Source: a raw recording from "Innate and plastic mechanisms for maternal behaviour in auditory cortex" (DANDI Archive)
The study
The authors image calcium in excitatory or inhibitory neurons of the auditory cortex of female mice while playing pure tones, recorded pup distress calls, or calls made faster or slower. They ask how much of the cortex's sensitivity to pup calls is innate, and how experience with pups and oxytocin shape it.

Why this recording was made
It is one of many, made in different mice, at different co-housing stages and with different sounds. Mouse NV33 (C57BL/6), a virgin female co-housed with a mother and litter, was imaged in vivo after 5 days of co-housing. Pure tones in half-octave steps were played, but sound times are not stored, so no change can be tied to a particular tone. Two-photon imaging, one grey panel: a calcium indicator (type not recorded) in inhibitory neurons; a cell brightens as calcium rises with firing. The clip lasts 58.62 s (230 frames, about 3.9 per second), from raw frames 398-631 of 1450. Each frame is a centred running mean of 5 (1.3 s), which blurs fast changes, with light spatial smoothing and fixed contrast. Fine flickering grain is photon noise. Motion and bleaching are not corrected; scale is not recorded; the picture may be rotated or mirrored. The excerpt was not chosen for its content and may be uneventful.

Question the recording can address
Do any inhibitory neurons change brightness during the tone session, which ones, and when?

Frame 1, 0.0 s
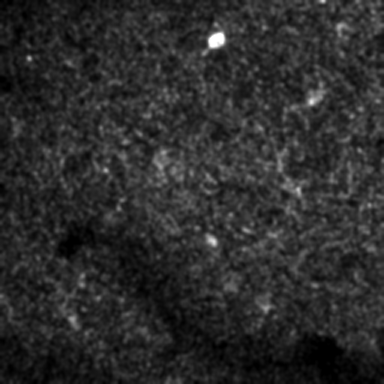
Inhibitory interneurons of the auditory cortex are being watched in a living virgin female mouse after five days of co-housing with a mother and litter. These GABA-releasing cells are known to be a minority among excitatory neurons, and they set how strongly, how briefly and how selectively those neighbours respond to sound. Spikes open voltage-gated calcium channels, the indicator binds the incoming calcium, and the soma brightens, then fades over about a second or more as calcium is cleared. The tone session asks which of these cells are driven, and co-housing may have altered that tuning.

A single moment cannot show whether the tissue is at rest. A few somata stand only slightly above a mesh of fine axons and dendrites, whose glow could itself be raised calcium. One soma shows a faint ring, as expected when indicator fills the cytoplasm but not the nucleus. One compact soma with a short process is far brighter; it could be firing heavily, or hold excess indicator or chronically high calcium. Its signal looks saturated, so further rises there could be hidden. The dark band and patches are probably blood vessels, which carry no indicator and shadow tissue below.

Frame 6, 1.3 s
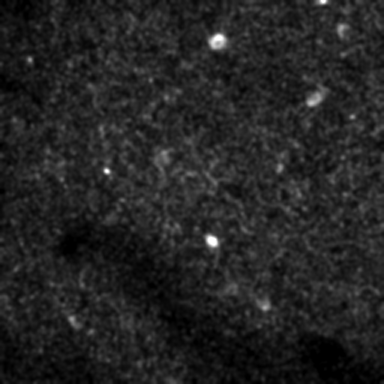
Calcium is probably clearing from inhibitory axons and dendrites across the tissue. The mesh and the diffuse glow between cells peak near 0.5 s, then fall together by about a quarter by 1.3 s, even over the shadowed band. A loss this broad and smooth suits an indicator returning toward baseline after shared activity that began before or around the start.

Movement in depth is probably added to it. Some fibres, including the branch leaving the elongated soma, vanish while other thin ones come into view, which clearance alone would not do. The brightest soma loses its short process and gains a dimmer centre, as if now cut through an indicator-poor nucleus. That makes indicator-filled nuclei, a common sign of overexpression, less likely in this cell.

Meanwhile, the small soma beside the dark band and a compact spot elsewhere brighten strongly from about 0.5 s. Calcium entry during firing could do this, but a shift alone could bring them into focus. If they fade while the surrounding fibres hold still, activity becomes likelier.

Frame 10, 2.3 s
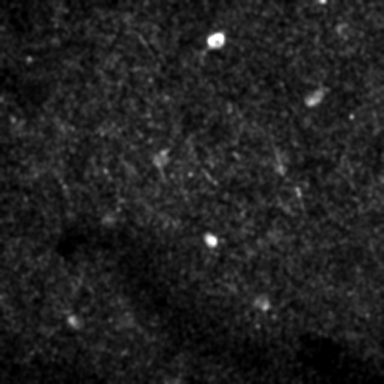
The inhibitory network is settling to its baseline: the diffuse glow of the axons and dendrites falls a little further and levels off by about 2.3 s, so the widespread calcium rise seen at the start has essentially cleared. With it gone, single somata and a few straight fibres stand out.

What changes now is mostly which structures are cut, so slow depth drift is likelier than firing. The brightest interneuron grows brighter, its dim centre narrows to a small off-centre spot and a short process reappears at its edge, while the curved mesh does not return. A calcium rise could add to this cell's brightening, but would not swap the fibres around it.

The compact spot that had flared fades steadily to near background. Calcium clearance could take about this long, but the fibres did not hold still, so it fails the test for activity; it is probably a process or the cap of a cell leaving focus. The small soma beside the dark band loses its thin process and shrinks slightly, yet stays bright, which leaves elevated calcium possible there.

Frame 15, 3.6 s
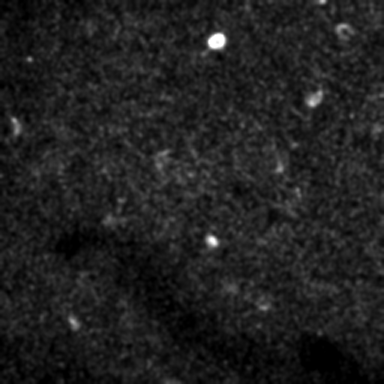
The cortex is probably still moving slowly through the focal plane, so each interneuron is being cut at a new level. The straight fibre segments fade by about 3.1 s without moving sideways much, and the branched soma in mid-field thins to a hazy remnant, as does the dim soma below the small bright one.

Two other interneurons emerge over the same second: one becomes a clear broken ring around a dark centre, and another, at the tissue edge, a bright crescent. Both shapes fit indicator-filled cytoplasm around an indicator-poor nucleus, so the plane is probably nearing their middles. Calcium entry could add to their brightening, but it would not explain losing fibres and other somata at once.

The small soma beside the dark band stays bright though slightly narrower. That is compatible with sustained calcium, but the fibres have not settled, so the test is still open. The brightest cell's dim spot shrinks further, and its saturation hides any firing.

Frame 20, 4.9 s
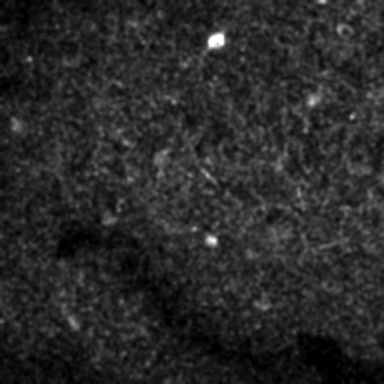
Inhibitory axons and dendrites begin a widespread calcium rise at about 4.6 s. Until about 4.4 s the glow between cells is nearly flat; by 4.9 s it is about a third above baseline, and a mesh of curved processes fills much of the tissue. A rise this broad, including diffuse light with no resolvable fibre, suggests many inhibitory processes taking up calcium together, within and outside the plane. A tone is one possible trigger, but sound times are unknown.

Slow depth drift continues beneath it. A straight fibre in mid-field emerges from about 3.8 s, before the rise. The ring-shaped interneuron fades to a thinner ring and the crescent at the tissue edge blurs into a weak patch, which a shared calcium rise would not do. The shadowed band looks narrower mainly because tissue along its edges is glowing more, so vessel constriction need not be invoked.

The small soma beside the band becomes rounder and slightly dimmer and does not share the rise. Strong indicator filling could explain its lasting brightness as well as sustained calcium, so persistence alone does not show firing.

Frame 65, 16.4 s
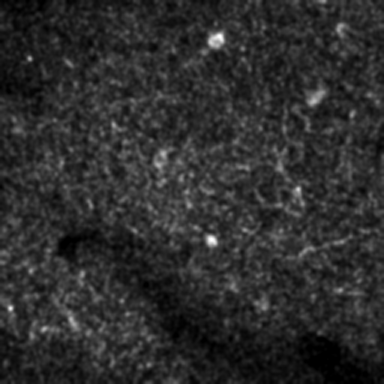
The inhibitory network produces three tissue-wide calcium transients, peaking at about 5.7, 10.8 and 15.7 s. Each lasts roughly 1.4 s at half height, part of that from the running mean, and lifts fluorescence between cells about 1.9, 2.2 and 1.6-fold over the whole field. Bent and branched axons or dendrites light up at the same sites in different events, then dim. The glow rises even over the shadowed band, so processes outside the plane probably contribute. The even spacing of about 5.1 s points to a repeated trigger, such as tones at a fixed interval; breathing is far faster.

Somata do not show matching rises, so the signal is mainly in processes. Movement in depth continues alongside: the elongated soma is faint during the first two events and sharp during the third, yet all three occur.

The small soma beside the dark band follows another course. It swells near 8.2 s and again at 13-15 s, between events, and dims during them. Firing delayed by 2-3 s is possible, but a changing cut is also plausible. The brightest interneuron is dimmer at 16.4 than at 4.9 s, with its dimmer interior showing.

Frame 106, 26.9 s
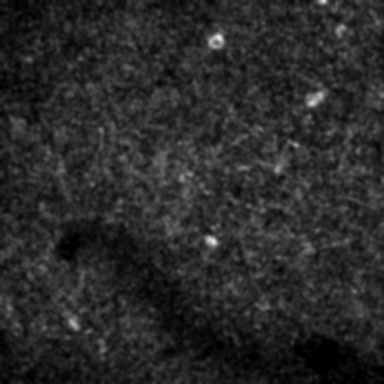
The network stays nearly quiet until about 25 s, then produces another tissue-wide calcium transient. A repeat about 5.1 s after the last would fall near 20.9 s, but the glow between cells changes by only a few percent there. From 25.3 s the axons and dendrites brighten again, peaking near 26.2 s at about 1.5 times baseline, close to two such intervals after 15.7 s. If tones set the rhythm, some may be ineffective here; that is a guess.

The elongated soma, far from the dark band, is a tentative candidate for firing. It brightens and compacts to a peak near 25.1 s, just before the mesh rises, and is about a third dimmer by 26.6 s. A calcium rise and clearance could take this long, but it also changes shape, so a different cut remains possible.

The small soma beside the band brightens near 18 s, then falls to its dimmest level from about 23 to 26 s and does not join the network event. The brightest interneuron ends as a clear ring, strengthening the case for an indicator-poor nucleus at mid-soma.

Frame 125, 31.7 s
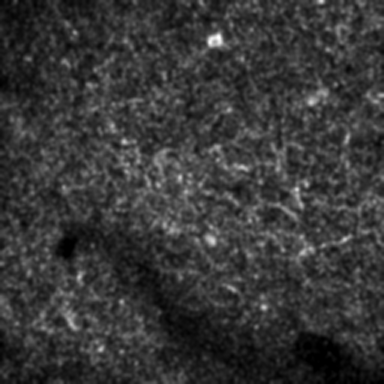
Inhibitory axons and dendrites fire off a strong shared calcium transient. From 30.2 s branched processes light up across much of the tissue, peaking near 31.2 s at about 1.85 times baseline and already dimming by 31.7 s. It follows the event near 26.2 s by about 5 s, and several of the same fibres return. Brain movement alone would have to brighten the entire field, including light over the shadowed band, so calcium entry is the better reading. Sounds can also trigger small whole-body twitches in mice [PMC13326863], so a tone could both excite processes and nudge the brain.

Before the event, the elongated soma fades gradually over about three seconds and two dim somata near the dark band emerge and fade. The glow between cells is steady then, so a slowly changing depth explains these well and weakens the elongated soma's candidacy for firing.

The small soma beside the band brightens to a peak near 30 s, then dims as the mesh rises. The brightest interneuron's ring fills in, leaving only a small dim spot, probably also a new level.

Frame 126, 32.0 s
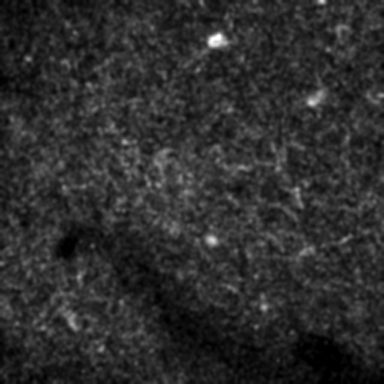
Calcium is probably being cleared from the inhibitory axons and dendrites after their shared transient. Between 31.7 and 32.0 s the glow of the tissue falls by about a fifth, and the processes dim together while keeping their positions and shapes, as indicator returning to baseline would do.

Three somata change in other ways. The brightest interneuron loses its dim spot and widens at one edge, the elongated soma brightens clearly, and the small soma beside the dark band stands out a little more, largely because its surroundings darken. Firing in these cells as the processes recover is possible, and so is release from inhibition by their neighbours. But the brightest cell's change of outline suggests that the cut has also moved slightly, so none of these rises can be assigned to firing.

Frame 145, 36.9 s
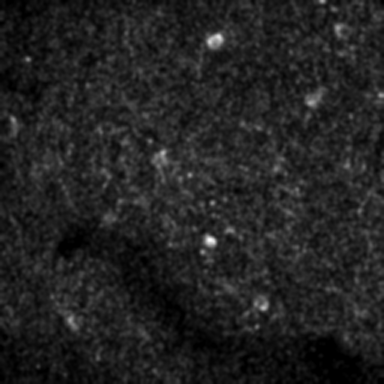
The shared calcium transient is over by about 32.5 s, and the inhibitory processes then stay near baseline. A further event at the roughly 5.1 s spacing would fall near 36.3 s, but the glow between cells changes there by no more than about a tenth.

The small soma beside the dark band swells to a saturated oval at 32.8-33.8 s, about two seconds after the network peak, and is back near its 32.0 s brightness by 35.3 s. A burst of firing followed by clearance would look like this. But fibres around it also change: at 34.3 s a long, beaded process, probably an interneuron axon or dendrite, crosses mid-field and is gone a second later, too brief to be growth. Depth drift therefore remains a strong alternative.

The elongated soma is dimmer at 35.3 than at 32.0 s, when the brightest interneuron's outline also differs. By 36.9 s a soma near the dark band, earlier only a faint patch, shows a clear ring and a weak crescent reappears at the tissue edge, so the plane now probably cuts that cell near its middle. No change can be confidently assigned to firing.

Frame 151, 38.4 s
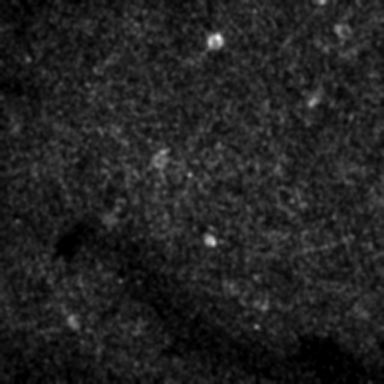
The cortex is probably drifting gradually out of the level that held the ring-shaped interneuron and the edge crescent. The ring keeps its outline until about 37.6 s, then breaks up into a weak patch by 38.4 s as the crescent fades too. Calcium clearance could dim both cells, but different fibres also come into view: the brightest interneuron's downward process disappears, and a thin straight fibre emerges across the tissue beyond the small soma by 38.1 s. The brightest cell's dim centre also becomes clearer, as a cut nearer its nucleus would produce.

The small soma beside the dark band dims mostly by 37.4 s, then holds nearly steady. The glow of the processes is near baseline throughout, so this fall is not tied to a network event. A modest calcium fall is possible, but small spots beside it, probably cross-cut processes, vanish by about 37.9 s, so depth remains likelier. No firing transient can be isolated.

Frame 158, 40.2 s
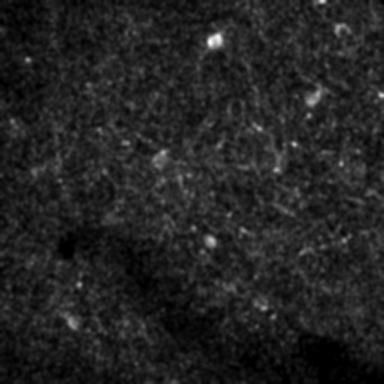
The cortex probably drifts into a plane with more processes in sharp focus, without a network calcium event. From 39.4 s, short axon or dendrite fragments and compact spots, perhaps varicosities or cross-cut processes, emerge together and sharpen through 40.2 s, yet the overall glow of the tissue rises by well under a tenth. A faint closed outline in mid-field, possibly a cell's rim, gives way to a short straight segment, and a faint soma near the dark band disappears. Sharper structures with almost no added diffuse light are what a new depth gives, unlike the earlier tissue-wide flashes, which roughly doubled that light.

The brightest interneuron's dim centre fills in, and the elongated soma widens and brightens as a separate spot appears beside it. Firing could add to either rise, but both cells also change shape.

The small soma beside the dark band brightens by about a quarter to a peak near 39.4 s, then dims to below its starting level by 40.2 s. A small calcium transient would fit, and so would movement past its brightest level.

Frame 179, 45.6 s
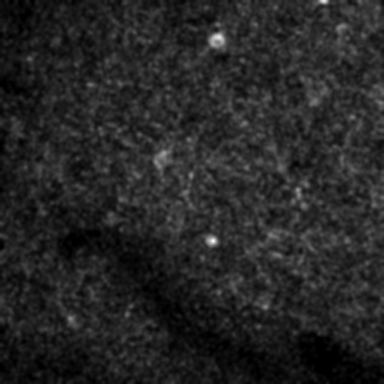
The small soma beside the dark band brightens strongly while the rest of the inhibitory network is quiet. It goes from dim at 41.0 s to a saturated oval by 42.0 s, is brightest near 43.0 s, and shrinks to a compact spot by about 45 s. A rise within about a second and a slower fall suit a burst of firing followed by calcium clearance. The glow between cells stays almost flat throughout, and no shared transient appears near 41.5 s, when the roughly 5.1 s spacing would place one. So this swelling cannot be the reverse side of a network flash.

Depth remains a serious alternative. The sharp fragments seen at 40.2 s vanish as the soma rises, a ring-shaped soma nearby brightens with it, and different processes appear as it falls, including a short fibre at 44.5 s that gives way to beaded pieces by 45.6 s. The elongated soma dissolves into haze and the brightest interneuron opens into a clear ring, both consistent with a new cut.

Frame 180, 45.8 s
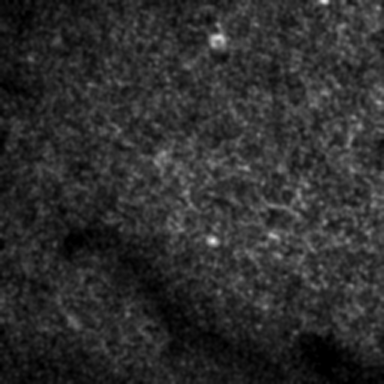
A new tissue-wide calcium transient is under way in the inhibitory processes. The glow between cells began rising just before 45.6 s and climbs by a further quarter in this single step. A gently bent fibre, probably an interneuron axon or dendrite, appears along its whole length beyond the small soma, and a short segment nearby brightens. A spike spreads along a process within milliseconds, so calcium entry would light a fibre all at once, and the rise in diffuse light favours that reading.

The brain also moves: the picture makes its largest sideways step so far, though far less than a cell's width. That could explain why the mid-field soma softens into haze, the nearby beaded pieces dim, and a compact spot across the dark band becomes an oblique streak. A tone or a sudden body movement could trigger both.

The brightest interneuron keeps its ring, slightly dimmer and less even, so the plane probably still passes near its middle. The small soma beside the band barely changes, giving no sign of a firing transient there.

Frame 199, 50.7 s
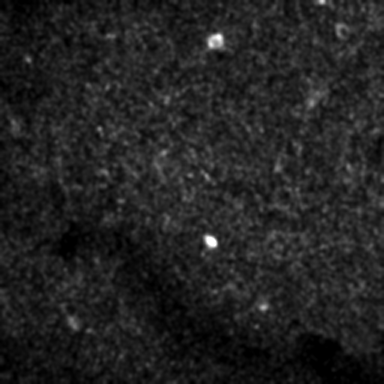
The network transient peaks near 46.6 s at about 1.7 times baseline and clears by about 47.6 s. The mesh and bent fibre fade as calcium falls, and somata hidden in that glow stand out again: the mid-field cell sharpens and several others emerge, including a ring-shaped one. Some of that sharpening is probably a changed depth as well. By 48.1-49.1 s a beaded process, probably an axon or dendrite, appears to run from the elongated soma, then breaks up by 49.9 s with the glow still flat, as a plane leaving it would show.

The small soma beside the dark band is the more interesting cell. It stays dim and round through 48.1-49.1 s although the mesh is already gone, then becomes a saturated oval by 49.9 s and roughly doubles its signal by 50.7 s. It therefore does not simply brighten whenever the network is quiet, and a burst of firing is plausible. However, the brightest interneuron also gains about a fifth around 49.7 s, and the beaded process and mid-field soma fade at the same time, so a small depth change remains a strong alternative.

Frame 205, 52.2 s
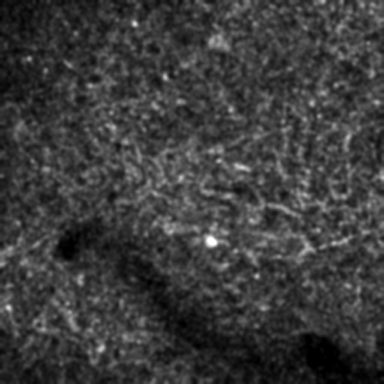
Another strong tissue-wide calcium transient runs through the inhibitory processes, about 5.2 s after the last. From 50.9 s a branching junction, a beaded fibre and many short axon or dendrite segments brighten in place, peaking near 51.8 s with the glow between cells about doubled. Many are the fibres lit in earlier events, as expected if the same axons and dendrites are driven again.

The brain probably also moves in depth here. The ring-shaped soma vanishes, and the brightest interneuron loses about half its own signal and fades to a hazy patch. Added glow would mask a soma but not remove its light, and firing elsewhere would hardly erase it. Strong inhibition could lower calcium, but not dissolve the outline. A sound-triggered twitch could pair the two, though no body movement was recorded.

The small soma beside the dark band shrinks and dims until about 51.7 s, then brightens and rounds by 52.2 s while the mesh is still bright and the brightest interneuron still faint. Added calcium is possible, but so is further drift.

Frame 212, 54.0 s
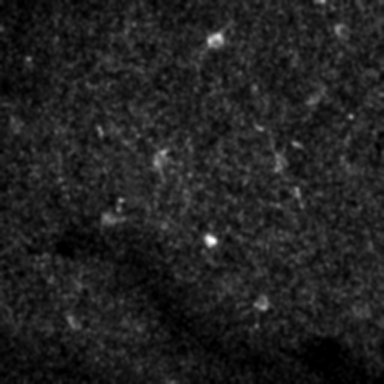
The inhibitory processes clear their calcium and return to baseline by about 53.2 s. The branching junction and beaded fibre fade in place as the glow between cells falls by more than 40 percent. A change of depth probably overlaps with this, because the brightest interneuron regains a ring only slowly, and the mid-field soma and one beyond the small soma emerge.

From 53.2 s the glow is flat and drift seems slow. Two thin processes come to converge on a faint body, probably dendrites meeting an interneuron's soma, and another soma appears at the dark band's edge.

The small soma beside the band keeps growing from 52.2 s to a saturated oval near 53 s, about a second after the network peak, then dims by at least a fifth by 54.0 s. A brief calcium rise in this cell, following the network's, would fit that timing. Neighbouring somata sharpen while it falls, however, so drift past its brightest level explains it as well.

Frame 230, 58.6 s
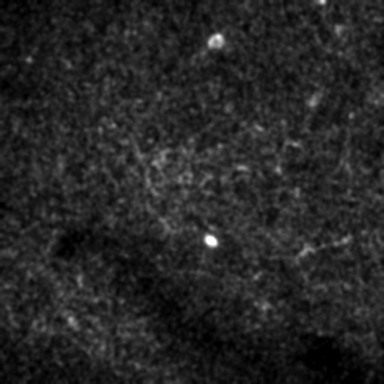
The inhibitory network is quiet until about 55.5 s, then gives another tissue-wide calcium transient, about 5 s after the last. A dense mesh of axons and dendrites and the diffuse glow rise together from 55.8 s, peak near 56.8 s at about twice baseline, and mostly fade by 57.9 s. Many fibres match those of earlier events, so the same processes are probably being driven again. The faint body where two dendrites seemed to converge had faded beforehand, which is better explained by drift.

The brightest interneuron dims during the event and its ring then recovers; masking by the glow, inhibition or a slight movement could each contribute. A short bent fibre disappears while a longer branched one persists and sharpens by 58.6 s, through different calcium clearance or a slightly different plane.

The small soma beside the band brightens by about 55.3 s, before the network rise, dims during it, then brightens again by 58.6 s. Its firing is possible but unproven. Across this clip the shared transients in processes are the clearest sign of activity, while no single interneuron's firing can be confidently isolated.

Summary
Inhibitory interneurons restrain and shape cortical responses to sound; spiking admits calcium, which brightens their somata and processes. Here inhibitory axons and dendrites produce brief calcium transients over the whole field, peaking near 5.7, 10.8, 15.7, 26.2, 31.2, 46.6, 51.8 and 56.8 s, with one already near its peak as the clip opens. Each lifts the glow between cells about 1.5- to 2.2-fold for roughly 1.4 s at half height (lengthened by the averaging), and many of the same fibres return. They fit a clock of about 5.1 s, with weak or absent events near 20.9, 36.3 and 41.5 s. A matching spacing recurs in a recording from another mouse hearing tones, so sound timing is the likeliest trigger, though sound times are not stored. Breathing or random posture shifts would not explain a shared interval.

Depth movement is also present. Between events, fibres replace one another and somata change shape, as when a ring-shaped interneuron appears at 36.9 s and is lost by 38.4 s. For most somata followed, brightness is partly predicted by which surrounding fibres are in focus, so somatic changes are not clean readouts of firing. No lasting change in firing is evident.

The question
Yes for inhibitory processes, uncertain for single cells. The processes brighten together at the eight times above; their parent cells cannot be named, and many probably lie outside the plane. The frames at 31.0, 51.7 and 56.8 s show the mesh well, and 45.8 s shows one event beginning. In-plane somata do not show matching rises, perhaps because calcium signals per spike are smaller in inhibitory than excitatory cells [PMC6664352] and because glow and movement hide them. Among somata, the small one beside the dark band changes most: bright near 8, 14, 33, 43, 50, 53, 55 and 58.6 s, usually between events, and dim near 25 and 48 s. Its firing is possible but unproven. The elongated soma near 25 s is weaker evidence. Without tone times, none of these is a demonstrated sound response.

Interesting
1. The shared transients keep a spacing of about 5.1 s but skip three beats. Tones at a fixed interval with some frequencies ineffective would do this. Sounds can also trigger small whole-body twitches in mice [PMC13326863], so arousal or movement may contribute. I am confident of the spacing and of the whole-field rise, less so of the route. Recover tone times, film the face and body, and add a calcium-insensitive label.

2. The small soma dims during many events and often peaks one to three seconds later, yet it also swells near 43 s with no event. Inhibition by other interneurons followed by rebound is a guess; depth drift is at least as likely. Volumetric imaging or cell-attached recording would separate them.

3. The events differ in strength and place: the 10.8 s event is strongest, and the 46.6 s event is weaker across the dark band than on the near side, while most others are not. Frequency-tuned processes could do this, as could different depths; confidence in tuning is low. Repeat each tone in random order with depth correction, and compare responses before and after co-housing.

